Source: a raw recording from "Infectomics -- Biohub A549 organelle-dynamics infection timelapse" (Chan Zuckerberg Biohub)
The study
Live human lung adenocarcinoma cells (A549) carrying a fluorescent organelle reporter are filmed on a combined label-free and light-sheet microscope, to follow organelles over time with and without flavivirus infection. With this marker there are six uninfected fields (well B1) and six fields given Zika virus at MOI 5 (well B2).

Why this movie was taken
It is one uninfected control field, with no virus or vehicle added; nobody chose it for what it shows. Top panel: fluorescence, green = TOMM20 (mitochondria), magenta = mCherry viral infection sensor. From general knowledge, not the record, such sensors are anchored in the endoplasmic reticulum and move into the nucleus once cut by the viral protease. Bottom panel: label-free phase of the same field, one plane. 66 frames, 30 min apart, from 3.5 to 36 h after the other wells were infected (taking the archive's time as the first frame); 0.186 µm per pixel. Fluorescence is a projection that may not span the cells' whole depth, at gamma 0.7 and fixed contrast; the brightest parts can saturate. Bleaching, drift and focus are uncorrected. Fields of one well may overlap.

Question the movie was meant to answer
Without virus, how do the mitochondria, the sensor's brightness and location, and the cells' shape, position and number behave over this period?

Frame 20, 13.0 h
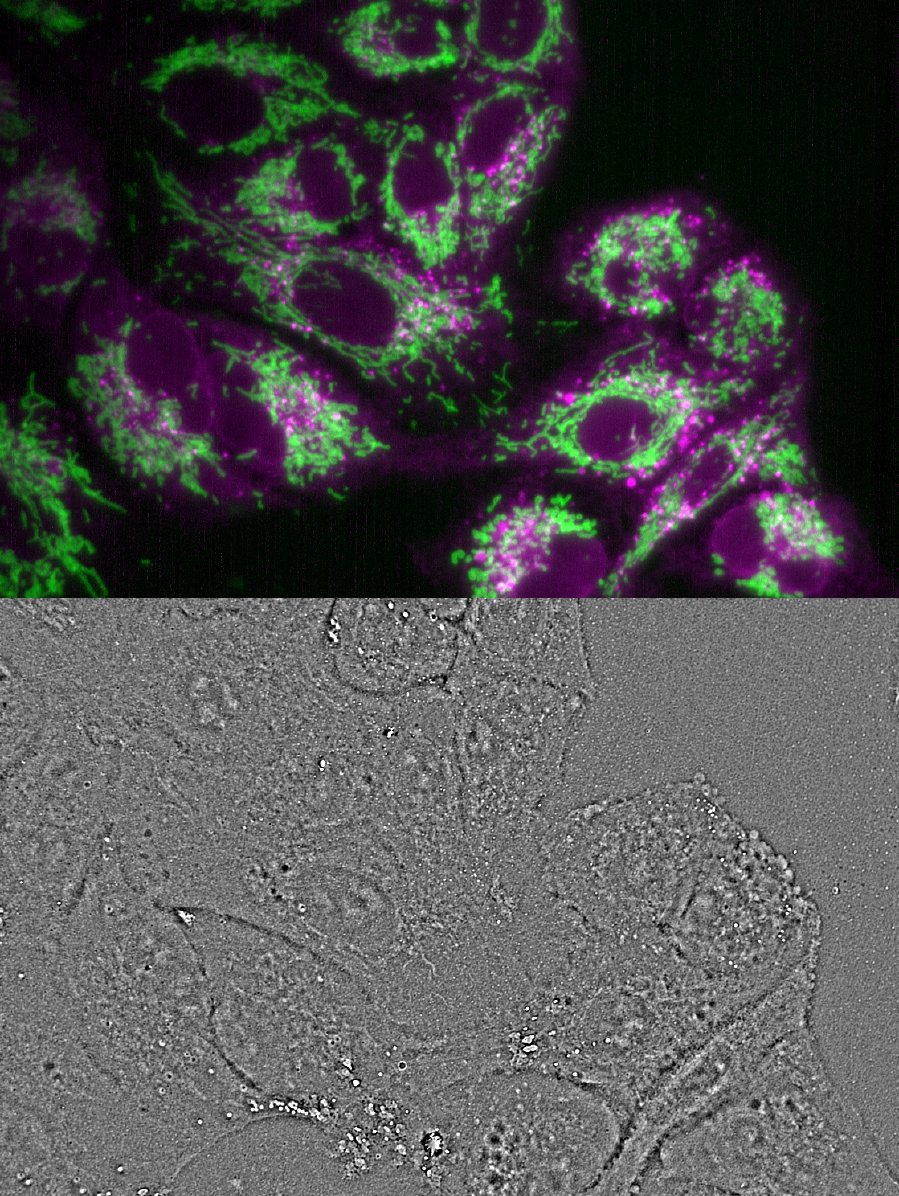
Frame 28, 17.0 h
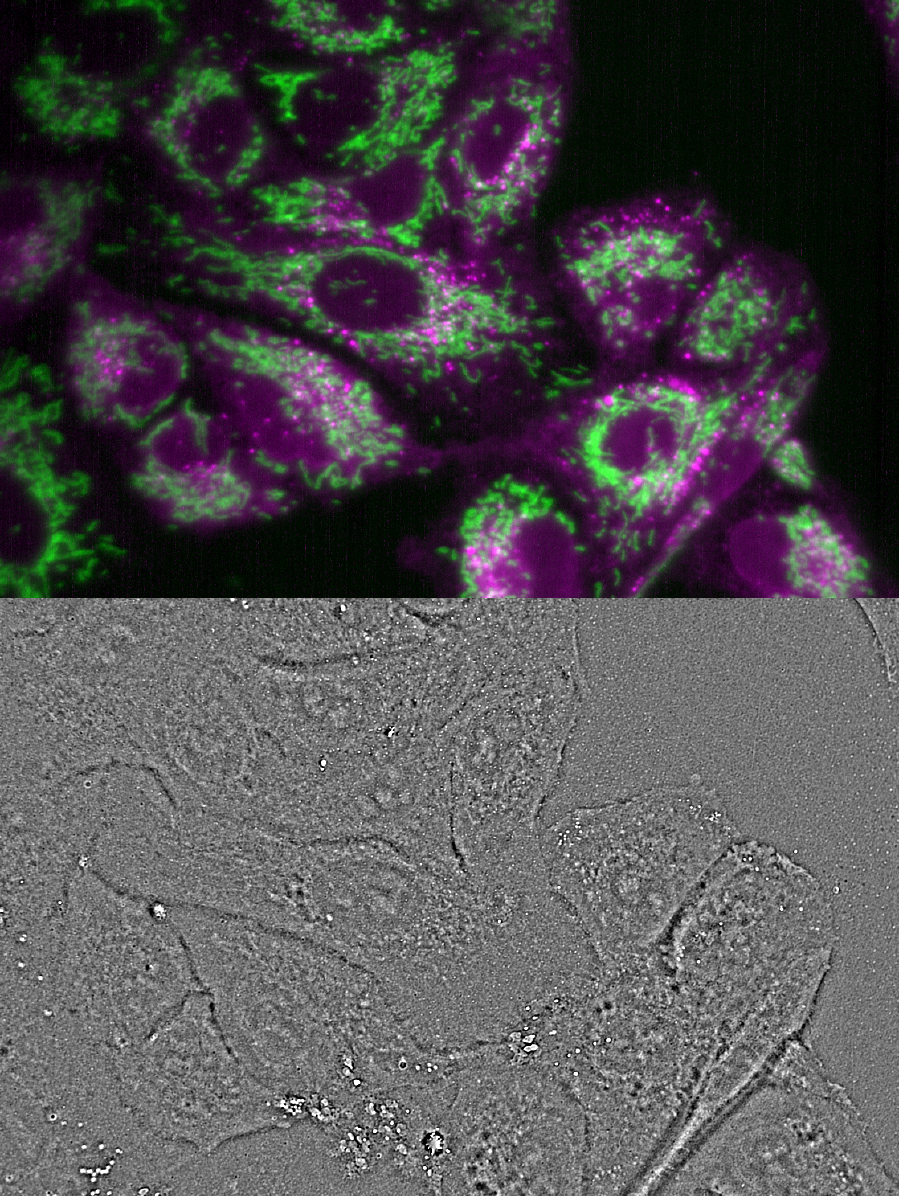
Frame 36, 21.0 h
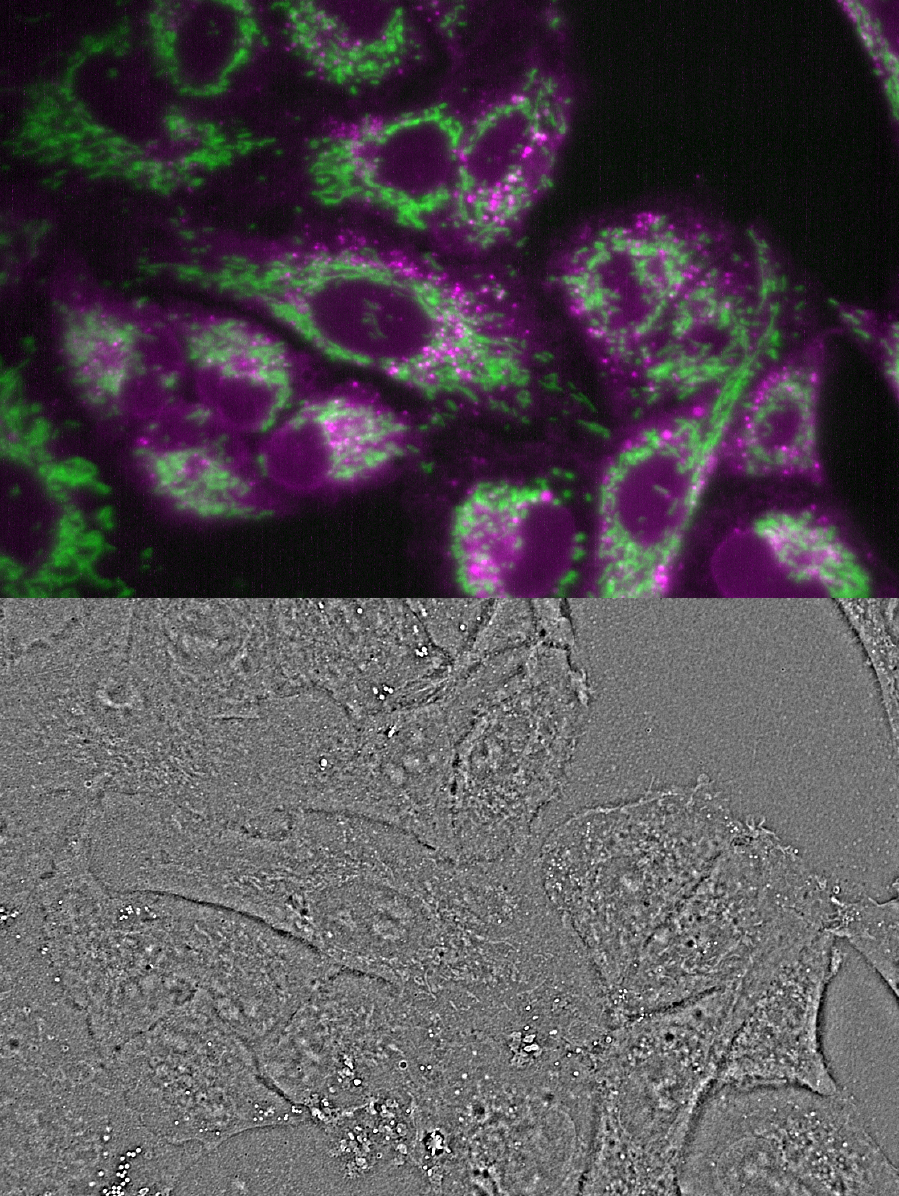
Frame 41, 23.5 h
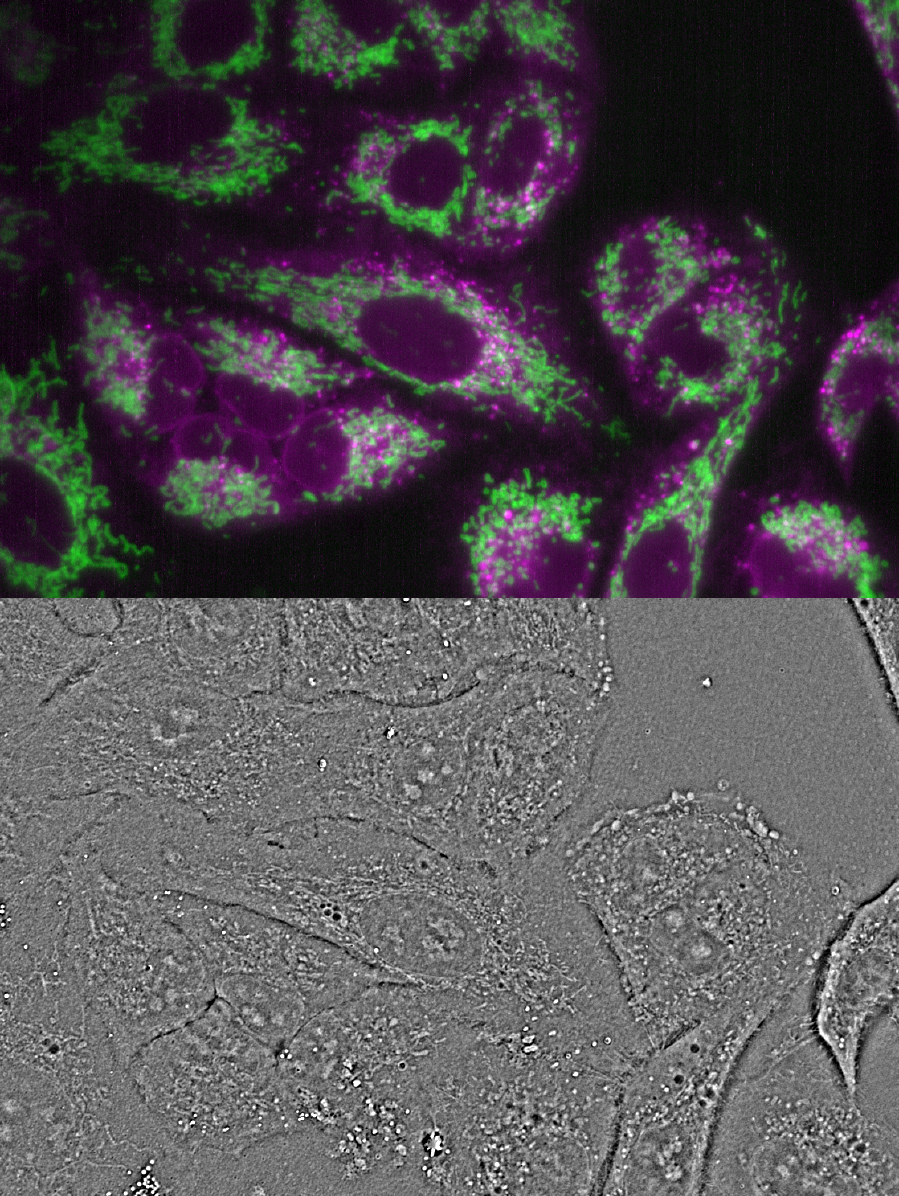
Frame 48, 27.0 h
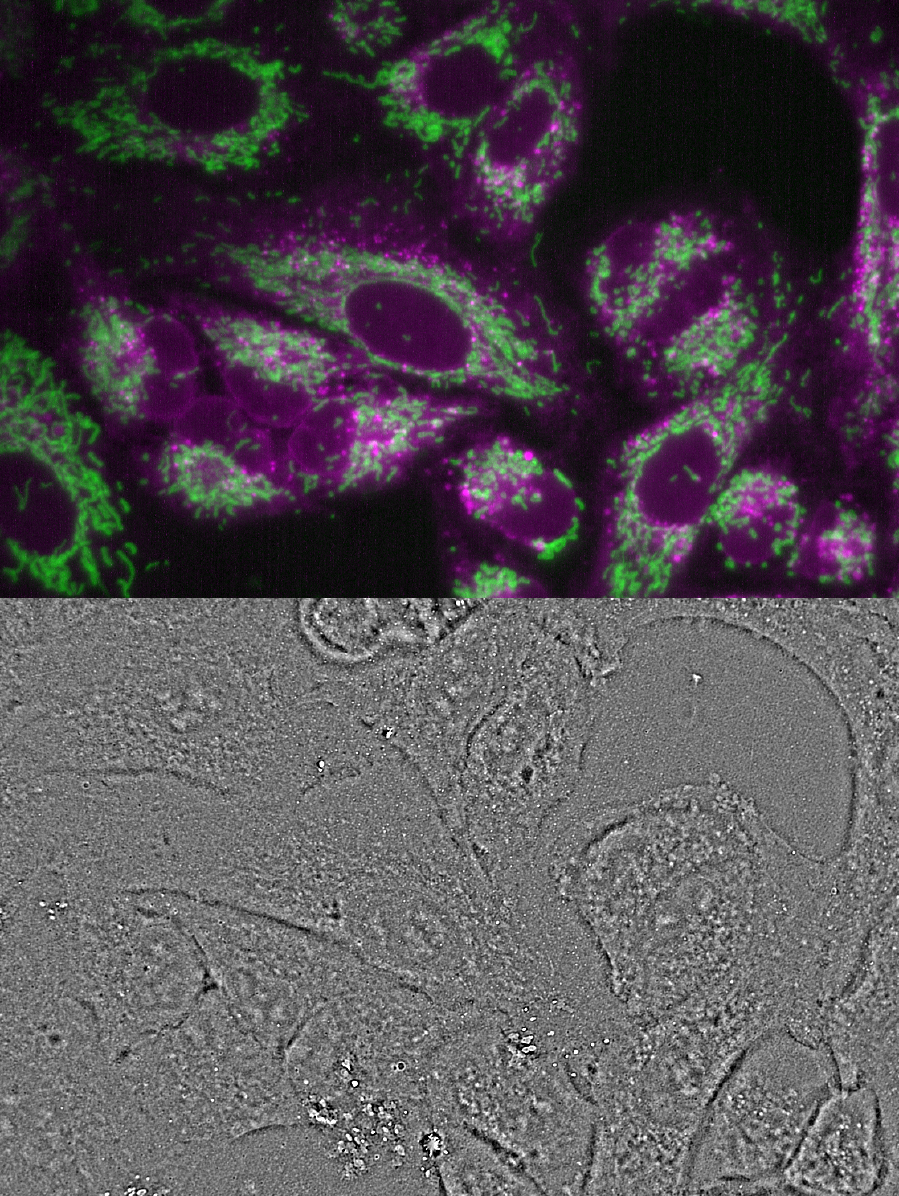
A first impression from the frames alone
A short TOMM20-positive rod stays inside the nuclear outline for about 14 h and recurs in other nuclei. Seen: from 12.5 h a small line or Y of TOMM20 signal lies well inside the otherwise clear nuclear profile, in nearly every sharp frame to 27.0 h. Over the same period the rest of the network is rebuilt from ring to long bundle and the nucleus moves many micrometres. The rear daughter shows rods or loops over its nucleus by 31.0-32.0 h, and the bright-sensor cell shows short lines and later hairpins over its nucleus at 29.5-36.0 h. The notes never mention the rod. Inference: such stability is odd for a free mitochondrion drifting over the nucleus and fits one held in a nuclear groove or invagination, perhaps set by a perinuclear actin or microtubule cable. A mitochondrion pressed above or below the nucleus is the simpler alternative, because the fluorescence is a projection.

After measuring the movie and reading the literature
Mitochondria along a lasting nuclear crease, one cell
In one uninfected lung cancer cell, a thin line marked by the ER-anchored sensor lies at about the same spot on the nucleus for many hours (by eye about 20, until the cell divides) and turns with the nucleus, and mitochondrial signal lay at that spot in 9 of 11 measurable frames; whether the line is a fold in the nuclear surface with mitochondria inside it could not be tested without depth.

This is one cell, and the deciding test, depth from the z-stacks or a lamin label, could not be run.

The first reader saw a mitochondrial rod that stayed inside a nuclear outline and guessed that it sat in a groove. What stays is not one unchanging rod but a thin line in the other channel, the mCherry sensor, with mitochondria along it. By eye the line runs from about 7.5 h to 27.5 h, faint around 24-26 h, and the cell then divides. The TOMM20 signal changes: a dot or off the line, then a bar or Y, then dots, then a bar.

In 11 frames kept by mask quality, I aligned the nucleus to its long axis. Among pairs with axes more than 25° apart, the sensor pattern correlated at 0.28 aligned and 0.01 unrotated; shuffled axes averaged 0.08, p = 0.002. So the line turns with the nucleus. With its position predicted from the other frames, TOMM20 was there in 9 of 11 frames and at mirror positions in 3 of 33.

Some results go against this. The sensor line was missing at the predicted place in 3 of 11 frames, two of them late, so its identity across the full 20 h rests on eye. Regressing out TOMM20 cut the aligned correlation to 0.13 (0.04 unrotated), so the channels partly co-vary. Bleed-through alone does not fit, because the line is clear at frames 17-19 without matching TOMM20 and other small mitochondria had median sensor excess zero, though 2 of 9 were positive. Phase shows no groove.

The projection could have produced the apparent 'inside': mitochondria, or an ER strand, on top of a smooth nucleus would look the same. It would not by itself produce co-rotation. Averaging did not create the line, which is visible in single frames. A nuclear-envelope fold is the best explanation, at about 70%; that mitochondria lie in it is inferred, and its cause is untested.

Recurrence was not confirmed. Mitochondria cross the daughter's and bright-sensor cell's nuclei with no lasting line seen, and measuring them failed. Three other movies gave no comparable case in a low-sensitivity search.

Invaginations highly stable in interphase are known (PMC9243388), and EM shows mitochondria in nuclear folds of heart cells (PMC7140638). What remains as new is small: mitochondria found again and again at one such line in one living cell until it divides.

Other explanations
1. Free mitochondria pressed above or below a smooth nucleus. For: projection; such mitochondria exist off the line and in other nuclei. Against: does not explain the sensor line, its co-rotation, or 9 of 11 versus 3 of 33 occupancy. About 10% for this nucleus; the likeliest reading for the daughter and bright-sensor cell.

2. An ER strand, or a cytoskeletal cable with ER, attached to an unindented nucleus, carrying mitochondria. For: identical in projection; sensor and TOMM20 partly co-vary. Against: long stability through shape change is easier for the envelope itself (inference). About 20%.

3. Bleed-through, camera column stripe or repeated frame. Against: line without matching TOMM20 at 17-19 and sensor without TOMM20 at the predicted place in frame 47; nine off-line TOMM20 objects had median sensor excess 0; stripes are fixed and vertical, the line moves and tilts. For: correlation drops by about half after regressing TOMM20, and 2 of 9 off-line objects in frames 44-45 had sensor excess 4 and 12. As sole cause under 5%.

4. A neighbouring cell's protrusion. Against: co-rotation; gone at this cell's own division. Under 5%.

5. Mitochondria free in the nucleoplasm. No evidence. Under 3%.

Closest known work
PMC9243388 (opened, passages), the nearest paper opened: review of the nucleoplasmic reticulum. Same: double-membrane invaginations continuous with ER, common in cultured cells, and, citing Broers 1999, 'highly stable during interphase' in long-term GFP-lamin imaging. Differs: lamin label; no mitochondria followed in one fold in the passages read. Left as new: mitochondrial signal repeatedly at one such line over many hours in a living cell up to division, in one cell. Its reference list has Lui 2003, 'The nucleus of HeLa cells contains tubular structures for Ca2+ signaling with the involvement of mitochondria' (title only seen), which may already cover part of this.

PMC7140638 (opened, passages): EM of cytoplasm and mitochondria inside nuclear invaginations of rodent cardiomyocytes; states confocal cannot separate invagination from nucleoplasm. Differs: postmitotic heart cells, no many-hour tracking.

PMC2134289 (Fricker 1997): tried, not in the open collection.

PMC5547041 (opened, passages): invaginations can form in interphase without mitosis; no mitochondria in passages.

PMC12174318 (opened, passages): microtubule-dependent envelope invaginations after PARP inhibition; different setting.

PMC3599436 (opened, passages): calcium signalling along invaginations; no matching observation.

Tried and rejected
Automatic segmentation on TOMM20 holes failed in many frames (leaks at 39, 40, 43; concave masks where the line meets the rim), so largest-bright-object detection was not used for numbers. The manual-seed ray tracker gave wrong directions in several frames (25, 34-37, 40, 42, 44, 45); its r = 0.96 depends on excluding them. Frame-by-frame sensor-TOMM20 correlation (0.30) included bad frames and was not relied on. The on-line side of the bleed-through control had only two isolated objects. Held-out sensor failed in frames 20, 46 and 48 and TOMM20 in 20 and 47; frame 20's axis differs by about 40° from frame 21's, so it is probably misregistered, but it is kept in the counts. Testing the daughter and bright-sensor nuclei for sensor under their mitochondria failed: most masks leaked, and the two cleanest-sized bright-cell frames gave 1.3 and 10.9. Phase showed no distinct groove. Census tracks in other movies were rims or lobes. Literature searches listed no paper following mitochondria in one fold over many hours.

